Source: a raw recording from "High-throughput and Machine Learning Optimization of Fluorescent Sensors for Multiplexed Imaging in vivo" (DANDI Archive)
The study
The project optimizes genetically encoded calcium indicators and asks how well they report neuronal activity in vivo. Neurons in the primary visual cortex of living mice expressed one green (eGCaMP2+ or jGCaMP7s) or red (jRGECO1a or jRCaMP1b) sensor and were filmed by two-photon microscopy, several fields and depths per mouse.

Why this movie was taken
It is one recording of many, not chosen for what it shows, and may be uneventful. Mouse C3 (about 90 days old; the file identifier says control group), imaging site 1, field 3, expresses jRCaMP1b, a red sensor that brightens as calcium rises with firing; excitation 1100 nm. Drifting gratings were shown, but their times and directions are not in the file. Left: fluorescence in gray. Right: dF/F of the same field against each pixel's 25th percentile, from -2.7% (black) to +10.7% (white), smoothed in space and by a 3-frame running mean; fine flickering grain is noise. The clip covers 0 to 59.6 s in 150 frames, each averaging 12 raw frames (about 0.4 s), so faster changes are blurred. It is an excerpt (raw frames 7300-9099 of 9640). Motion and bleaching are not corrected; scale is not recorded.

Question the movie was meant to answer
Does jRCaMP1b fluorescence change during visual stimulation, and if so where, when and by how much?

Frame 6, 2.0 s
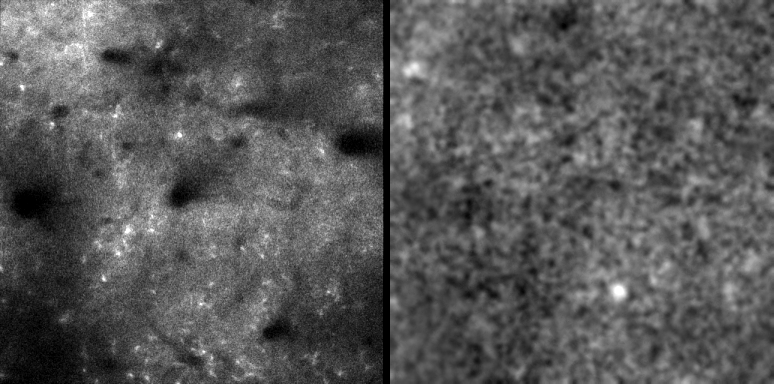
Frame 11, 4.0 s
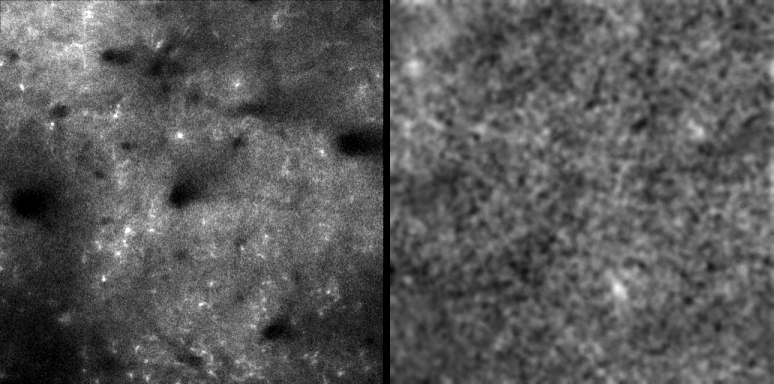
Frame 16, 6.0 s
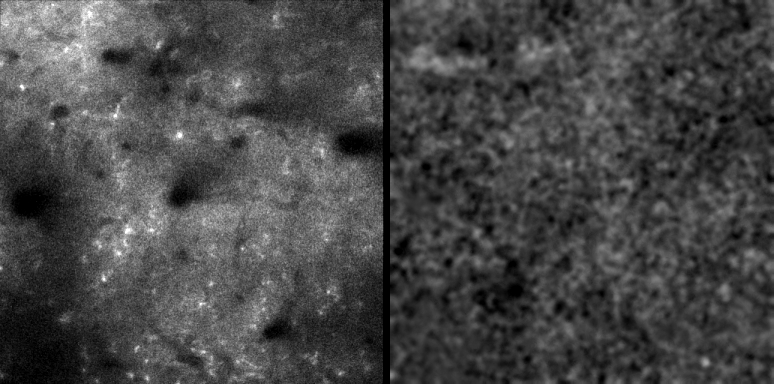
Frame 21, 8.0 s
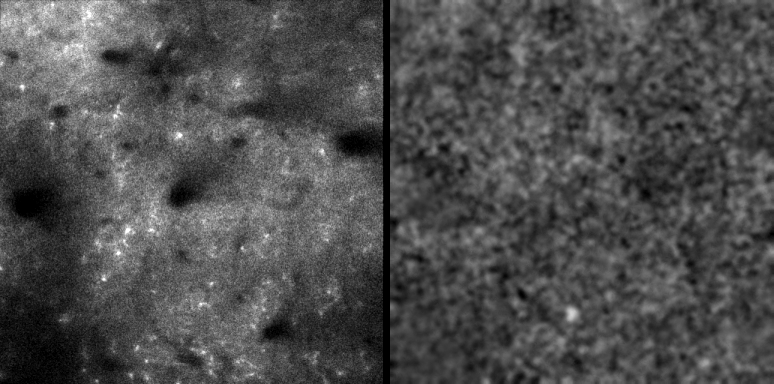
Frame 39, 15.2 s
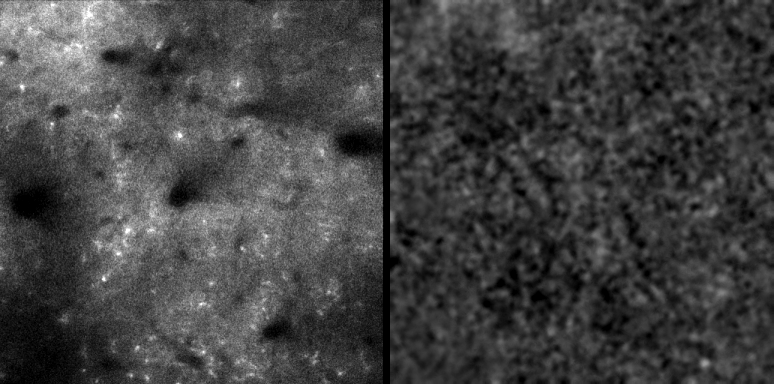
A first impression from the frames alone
Each set of active structures returns four cycles (about 32 s) later, as eight ordered grating directions would predict. Frames show the same positions lighting up on cycles 1 and 5, 2 and 6, 3 and 7, and 4 and 8, while the structures stay silent on most other cycles. V1 neurons are known to be orientation tuned, and opposite drift directions share an orientation. If eight directions run in order in 45 degree steps, partners fall four trials apart. The calcium data would then reveal the undocumented stimulus order. The order itself is inference, and each pairing rests on one repeat within this clip.

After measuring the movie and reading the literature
Same visual neurons respond again every fourth grating
In one mouse's visual cortex, 11 of 12 responsive spots had their two strongest responses exactly four stimulus cycles (about 32 s) apart, as expected if the same stripe orientation came back every fourth presentation; the stimulus log that would prove it is missing.

Two things cannot be tested here: no stimulus log exists, and no clip is long enough to compare 32 s with 64 s. A third test, of the order of directions, came out against the claim or at best undecided.

Neurons in mouse primary visual cortex usually prefer one stripe orientation and often respond to both directions of drift. The reader saw cell-sized spots brighten on one 8 s cycle and again four cycles later, and inferred eight directions shown in order.

The recurrence is real. All six named structures respond in the stated pairs, by about 4-11% of baseline, and stay near zero in most other trials. Of twelve responsive spots, eleven have their two strongest trials exactly four apart, against 1.7 expected. Their pattern correlation is 0.72 at lag four and negative at every other lag (p = 0.008), and spots chosen without reference to trials agree (p = 0.007). Whole-field maps do not show it in this movie (p = 0.14), so it belongs to a few spots. It was measured in the fluorescence panel, so the percentile baseline and running mean did not make it; averaging 12 frames could not either, and drift is about 0.1 px.

It repeats in all three other jRCaMP1b movies of this mouse (p = 0.010, 0.031, 0.006; together 0 of 2,000 shuffles), but not reliably in two jRGECO1a movies of another mouse (p = 0.11 and 0.94). The method matters: an earlier choice of spots missed it in 579. The same spots in the blank period show no such excess over six movies, and none of 200 draws of random positions reached the observed value. The claim is therefore limited to four movies of mouse C3.

The stimulus is inferred. The paper that introduced these sensors used a 4 s blank, a 4 s grating, eight directions 45 degrees apart and five trials each, 320 s in all. At 30 Hz that is 9600 frames, against 9640 here. A fixed order with opposite directions four trials apart explains what is seen, at about 80%. Four stimuli repeated would look the same in a clip this short. Consecutive 45-degree steps predict that neighbouring trials look more alike than trials two apart; this held with response-selected spots but not reliably with lag-blind ones.

No paper of this dataset was found. Orientation-tuned responses that repeat across trials with these sensors are already published. What is left as new is an annotation: the hidden schedule of these recordings appears to bring each orientation back every fourth trial. The deciding check is the whole recording with its stimulus log.

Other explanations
(1) Four distinct stimuli repeated ten times: gives the same lag-4 recurrence in a 60 s clip; the published protocol with eight directions speaks against it, the pixels do not. About 0.1. 
(2) Eight directions in a fixed, non-consecutive order with opposites four apart: the neighbour test was not robust, which allows it; one spot responding in adjacent trials 31-32 and again 35-36 weakly favours consecutive steps, but is one spot. About 0.2. 
(3) Random order with chance pairing: p = 0.007 in the main movie and 0 of 2,000 shuffles in the other three jRCaMP1b movies. Below 0.03 for mouse C3; not excluded for mouse C01 by the lag-blind test. 
(4) Spontaneous 32 s rhythm, vasomotion or motion: cell-sized spots take turns on an 8 s grid fixed to recording start, drift is about 0.1 px, blank-window control null. Below 0.02. Right-edge streaks are probably an edge artefact; a 10 px border was left out of spot analyses. 
(5) Processing: the 12-frame averaging and excerpting cannot place different spots on a four-trial cycle; the 25th-percentile baseline and 3-frame running mean were bypassed by using the left panel. Excerpting does limit the claim: one repeat per pair, no lag-8 test.

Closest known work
PMC4846379 (opened, Methods read), Dana et al. 2016, introducing jRCaMP1b and jRGECO1a: same sensors in mouse V1, 1040 or 1100 nm, 4 s blank plus 4 s grating, eight directions 45 degrees apart, 5 trials each, 40 trials, 320 s; transients stable across trials and tuned to orientation. Its Figure 3b caption suggests it plots such repeats with eight direction arrows. Differs: stimulus identities were known; presentation order is not stated in the Methods paragraph read; no recurrence analysis seen. Left as new: only that the unlogged schedule in this archive repeats orientation every fourth trial. 
PMC6181368 (passages opened), Thy1-jRGECO1a mice: eight directions, tuned V1 responses, averages of 5 trials; order not stated in passages read. 
PMC10441480 (passages opened): sensor engineering, no grating data found. 
A search for reading stimulus order from population calcium responses gave no direct match among titles and abstracts.

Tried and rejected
Measurements against the reading: whole-pixel maps, main movie p = 0.14, 579 p = 0.51, 588 p = 0.067, 587 p = 0.42 (584 p = 0.038 and 582 p = 0.027 in favour); early spot choice null in 579 and 587; response-selected 579 p = 0.077; lag-blind 588 p = 0.11 and 587 p = 0.94, jRGECO1a pooled p = 0.50; autocorrelation in 587 peaks at 23.6 s and is negative. 
45-degree neighbour test: lag 2 lowest with response-selected spots (-0.19, -0.31, -0.16 for lags 1, 2, 3); with lag-blind spots -0.06, -0.25, -0.25, odd versus 2,6 p = 0.043, but random positions gave p = 0.003 and lags 3,5 versus 2,6 p = 0.55: rejected as evidence. 
A single draw of random positions gave lag-4 p = 0.057; 200 draws away from the spots average 0.048 and never reach 0.284. 
Movies 588 and 587 gave more negative than positive peaks (230 vs 209, 201 vs 178), so their response-selected spots are unreliable. 64 s periodicity not testable.

